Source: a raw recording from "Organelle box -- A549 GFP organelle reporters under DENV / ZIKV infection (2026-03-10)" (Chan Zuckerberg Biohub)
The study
Live A549 human lung adenocarcinoma cells, each well carrying one GFP-tagged organelle marker (NPM1, H2BC21, ACTB, SLC3A2 or G3BP1), were imaged in 3D every 6 h on a spinning-disk confocal in two uninfected wells, one Dengue-virus well and one Zika-virus well per marker. The collection allows organelle appearance to be compared across these conditions.

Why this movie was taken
It is one field of an uninfected control well (B4) with GFP-tagged SLC3A2, a plasma membrane marker; no virus was added. Nobody selected it for what it shows. Left panel: GFP, a maximum projection that may not span the cells' whole depth, reduced in size, gamma 0.7, fixed contrast; the brightest parts can saturate. Right panel: label-free phase of the same field, one plane, reconstructed from brightfield. Scale 0.353 µm per pixel. Only 4 frames, at 0, 6, 12 and 18 h after the first frame, so cells can move, divide or detach unseen between frames. No channel reports infection, and the predicted nucleus and membrane channels are not shown. No correction for bleaching, drift or focus was added.

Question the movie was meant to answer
Without virus, what do cell number, shape, position and the SLC3A2 signal do over 18 h, if they change at all, as a baseline for the infected wells?

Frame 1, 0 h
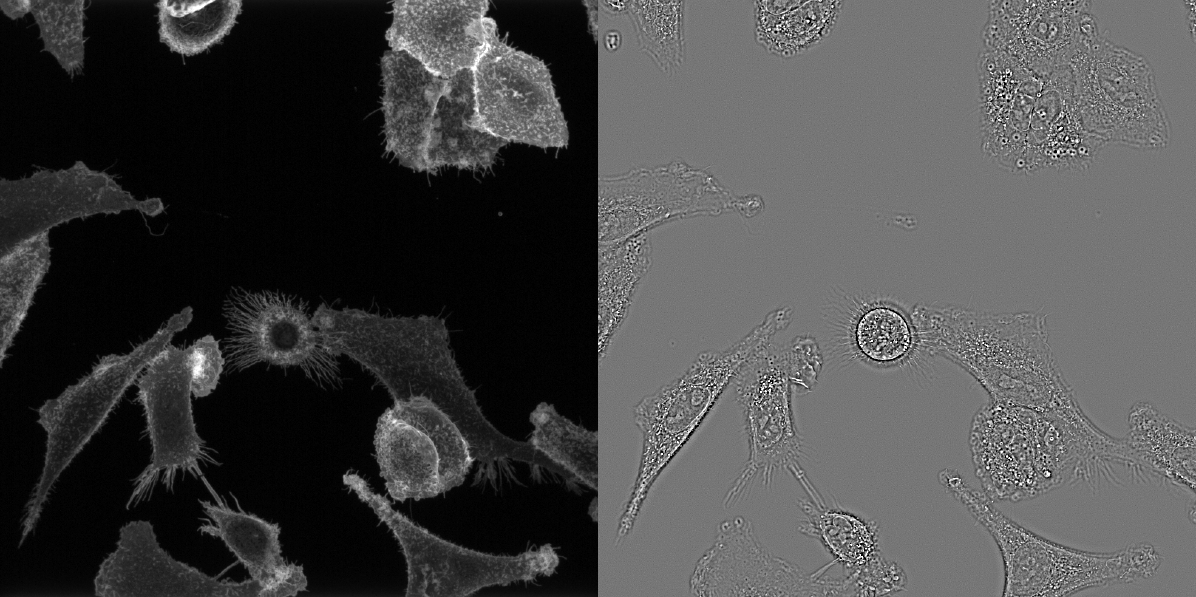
These A549 lung epithelial cells carry GFP on SLC3A2 (CD98 heavy chain), a single-pass membrane glycoprotein. In other work it pairs with light chains such as LAT1 to bring amino-acid exchangers to the cell surface, and it binds β-integrin tails, linking nutrient uptake to adhesion. Its signal therefore outlines the plasma membrane and its protrusions. With no virus added, this well asks how much growth, movement and division alone alter the cells and the marker over 18 h.

The culture is sparse and the cells are in different states. Several are elongated with narrow, drawn-out ends, suggesting polarised migration, while a small epithelial island has a stronger SLC3A2 signal where cells meet, probably because two membranes abut, fold or overlap there. One cell has rounded up, ringed by radiating membrane fibres. These are probably retraction fibres that keep it anchored as it enters mitosis, though phase resolves no chromosomes and early detachment is possible. Its dark centre probably reflects a projection that misses its top membrane. The close pair below the broad cell could be recent daughters or simply overlapping neighbours. Thin membrane strands join two other cells, perhaps left as they moved apart. Brightness varies between cells, probably through differences in expression and in membrane folding or thickness.

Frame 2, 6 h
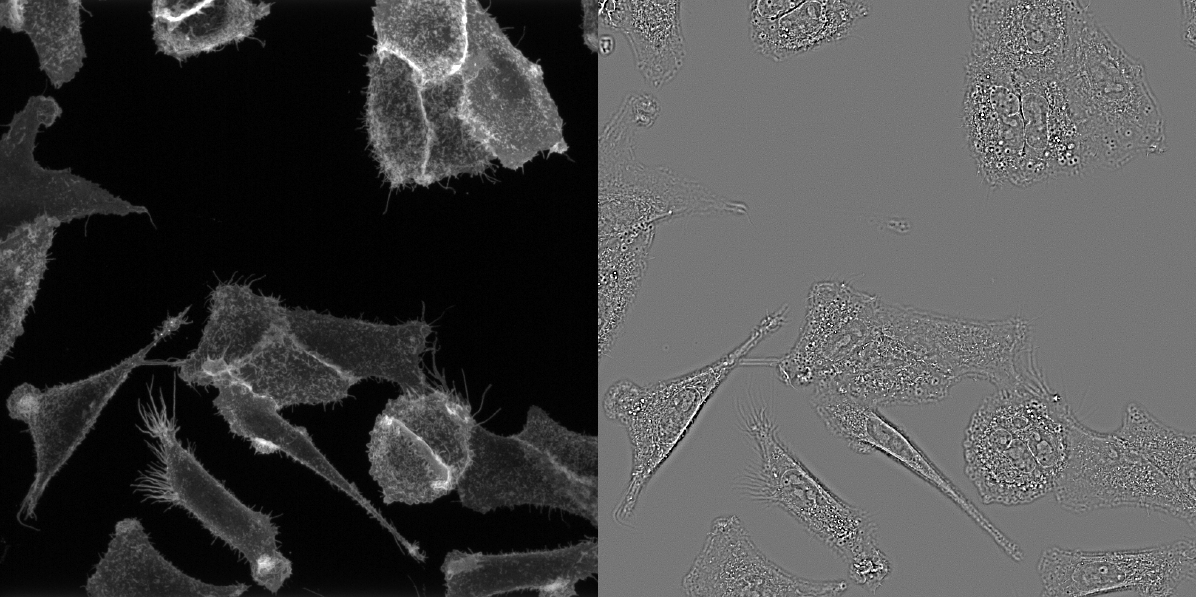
The rounded cell has most likely completed mitosis and its daughters have respread. In its place are two flat, adjoining cells with similar SLC3A2 levels and the same dense covering of short membrane projections. This weakens the early-detachment reading, but division fell between frames, so one respread cell joined by a migrating neighbour remains possible. After mitosis, cells generally rebuild integrin adhesions, which would explain flattening within 6 h.

The broad neighbour has probably shortened and now borders this group. The spindle cells have moved or reshaped too much for identities to be certain. One has a fan of fibres at one end and a blunt lobe at the other, probably retraction fibres behind a moving cell.

The close pair stays together, its curved border now a straight, bright line, favouring true contact over chance overlap. In the epithelial island, SLC3A2 borders are more continuous, with one matching line in phase, probably from closer membrane apposition rather than new SLC3A2 synthesis.

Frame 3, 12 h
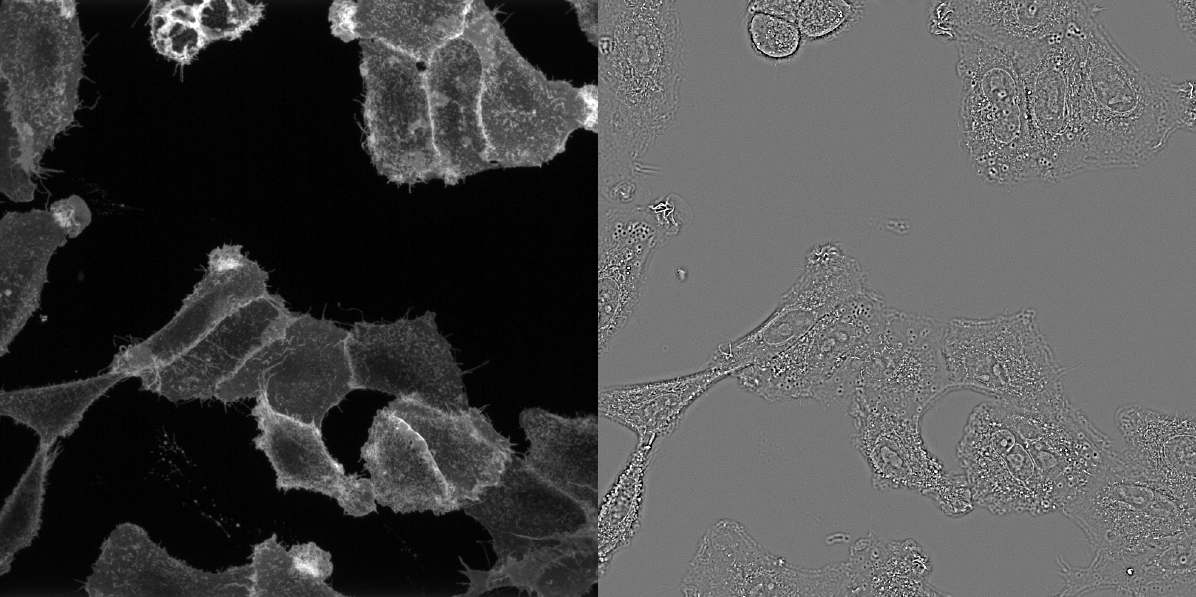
The cells migrate and gather into a chain, leaving SLC3A2-bearing membrane behind. The fibre-fringed spindle cell has gone, and marker-positive dots and broken threads mark where its fan and body lay. This supports the retraction-fibre reading: the fibres probably broke off as the cell moved away, possibly toward the lower cell with a ruffled lobe. A fainter line of dots lies where the long-tailed spindle cell's tip had been, which strengthens the view that this cell drew in its tail and became the compact cell now reaching the close pair. Dots also remain where a pointed process at the left withdrew.

The central cells now share long, marker-rich borders. The group's extra cell could have arrived or come from an unseen division. Ruffled lobes at several free edges probably reflect folded membrane.

At the upper field edge, the visible cell below the pair's border has been replaced by two abutting rounded bodies, each ringed by SLC3A2 and with a sharp phase edge. Where phase showed one nucleus 6 h earlier, neither body now shows a clear one. They are most likely sisters of one cell late in mitosis, though rounding of neighbours or early death remains possible. The right-hand island remains joined.

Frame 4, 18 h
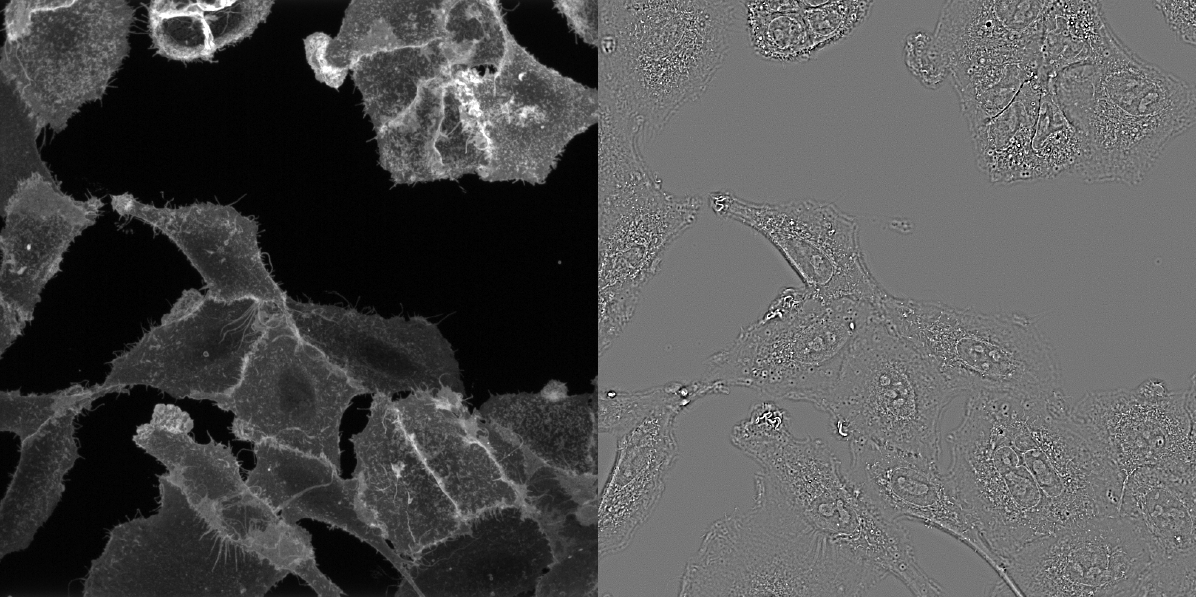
The cells keep spreading and exchanging neighbours while holding some contacts. Marker-positive cells now cover about 59% of the field, up from 44% at 12 h. The central chain has become a flatter cluster joined at multicellular corners. Its upper cell probably pivoted, since a narrow process with a ruffled tip reaches toward the left-hand cells. Below, an elongated cell, perhaps the lobed cell from below, lies across the former membrane trail and partly over a broad, flat cell. Nearly all the trail's site is now under cells, so the dots may be hidden, swept away or taken up.

The close pair spreads about 1.5-fold and keeps its straight SLC3A2 border, supporting stable contact. Its marker dims by about a fifth per area, probably as membrane flattens and unfolds. The central cluster shows little change in its typical level.

The upper rounded bodies have respread as two cells, each with a nucleus in phase, and a bright SLC3A2 border divides them where one nucleus lay at 6 h. Rounding, respreading and this new border make division of one cell likely and death unlikely.

In the island, intense marker patches appear and the cell outlines rise from four to about six, with a new border across the former left cell. Division there is probable, while crowding, overlap or cells entering from outside could explain the rest.

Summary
SLC3A2 is carried in the plasma membrane, so its signal follows how these A549 cells spread, fold, touch and divide. At 0 h the cells were sparse, including spindle-shaped cells, a small epithelial island and one rounded cell anchored by radiating fibres. By 6 h two flat, adjoining cells lay in its place, most likely daughters that had respread after mitosis. A fibre-fringed spindle cell had left by 12 h and another had probably drawn in its long tail, and SLC3A2-positive fragments marked both sites. Central cells meanwhile gathered into a chain with marker-rich borders. At the upper edge, two rounded bodies replaced one visible cell at 12 h and had respread by 18 h as two nucleated cells with a bright border between them, most likely a second division. By 18 h the chain had become a flatter cluster with changed neighbours, the close pair had spread while keeping its straight border, and the island had gained intense patches and outlines. Migration, adhesion and probable divisions thus built contacts where SLC3A2 signal concentrated.

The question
The movie answers much of it. Without virus, marker-positive cells grow from about 33% of the field at 0 h to 39, 44 and 59% at 6, 12 and 18 h. Three other uninfected fields also rise, from 37-46% to 62-77%, so increasing cover is part of the baseline. Cell number rises, by eye from roughly 20 to roughly 30 outlines, partial cells included. Divisions are likely at the rounded cell (0-6 h) and upper edge (6-18 h), and probable in the island (12-18 h), but edge crossings prevent an exact count. Spindle cells move or reshape by 6 h, a chain forms by 12 h and rearranges by 18 h. SLC3A2 stays at the cell surface, and its mean displayed brightness per covered area is steady (within about 10%), so no overall loss or marked bleaching appears. It redistributes to new contacts, ruffles and island patches, while the spreading close pair dims. No clear death appears. SLC3A2 amount per cell cannot be judged, because folding, flattening, partial projection and saturation all affect brightness.

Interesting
1. Departing or retracting cells left SLC3A2-positive dots and threads at three sites at 12 h, almost all under cells by 18 h. They could be broken retraction fibres or migrasomes, which in other work form on such fibres and can be taken up by neighbours (PMC9817827). Deposition is fairly certain, uptake speculative because overlying cells hide the sites. Image every few minutes with a tetraspanin-4 marker and an acidic-compartment dye.

2. Ruffled, marker-rich lobes recur at cell ends in all frames. At 6 h one sits opposite the retraction fan, so it may be a leading edge, perhaps with macropinocytosis. Confidence is moderate for folded membrane, low for function. Track lobes against direction of travel, add fluorescent dextran and inhibit Rac or PI3K.

3. The close pair keeps a straight border from 6 to 18 h while neighbours rearrange and its own area doubles. Stable adhesion, possibly between sisters, could explain this. Phase shows two nuclear outlines in one member at 12 and 18 h, so it may be binucleate, perhaps after an earlier failed cytokinesis. Persistence is clear, kinship unknown and binucleation tentative. Add a nuclear marker, trace lineages, deplete E-cadherin, and compare SLC3A2 with a generic membrane dye to separate true enrichment from doubled membrane.

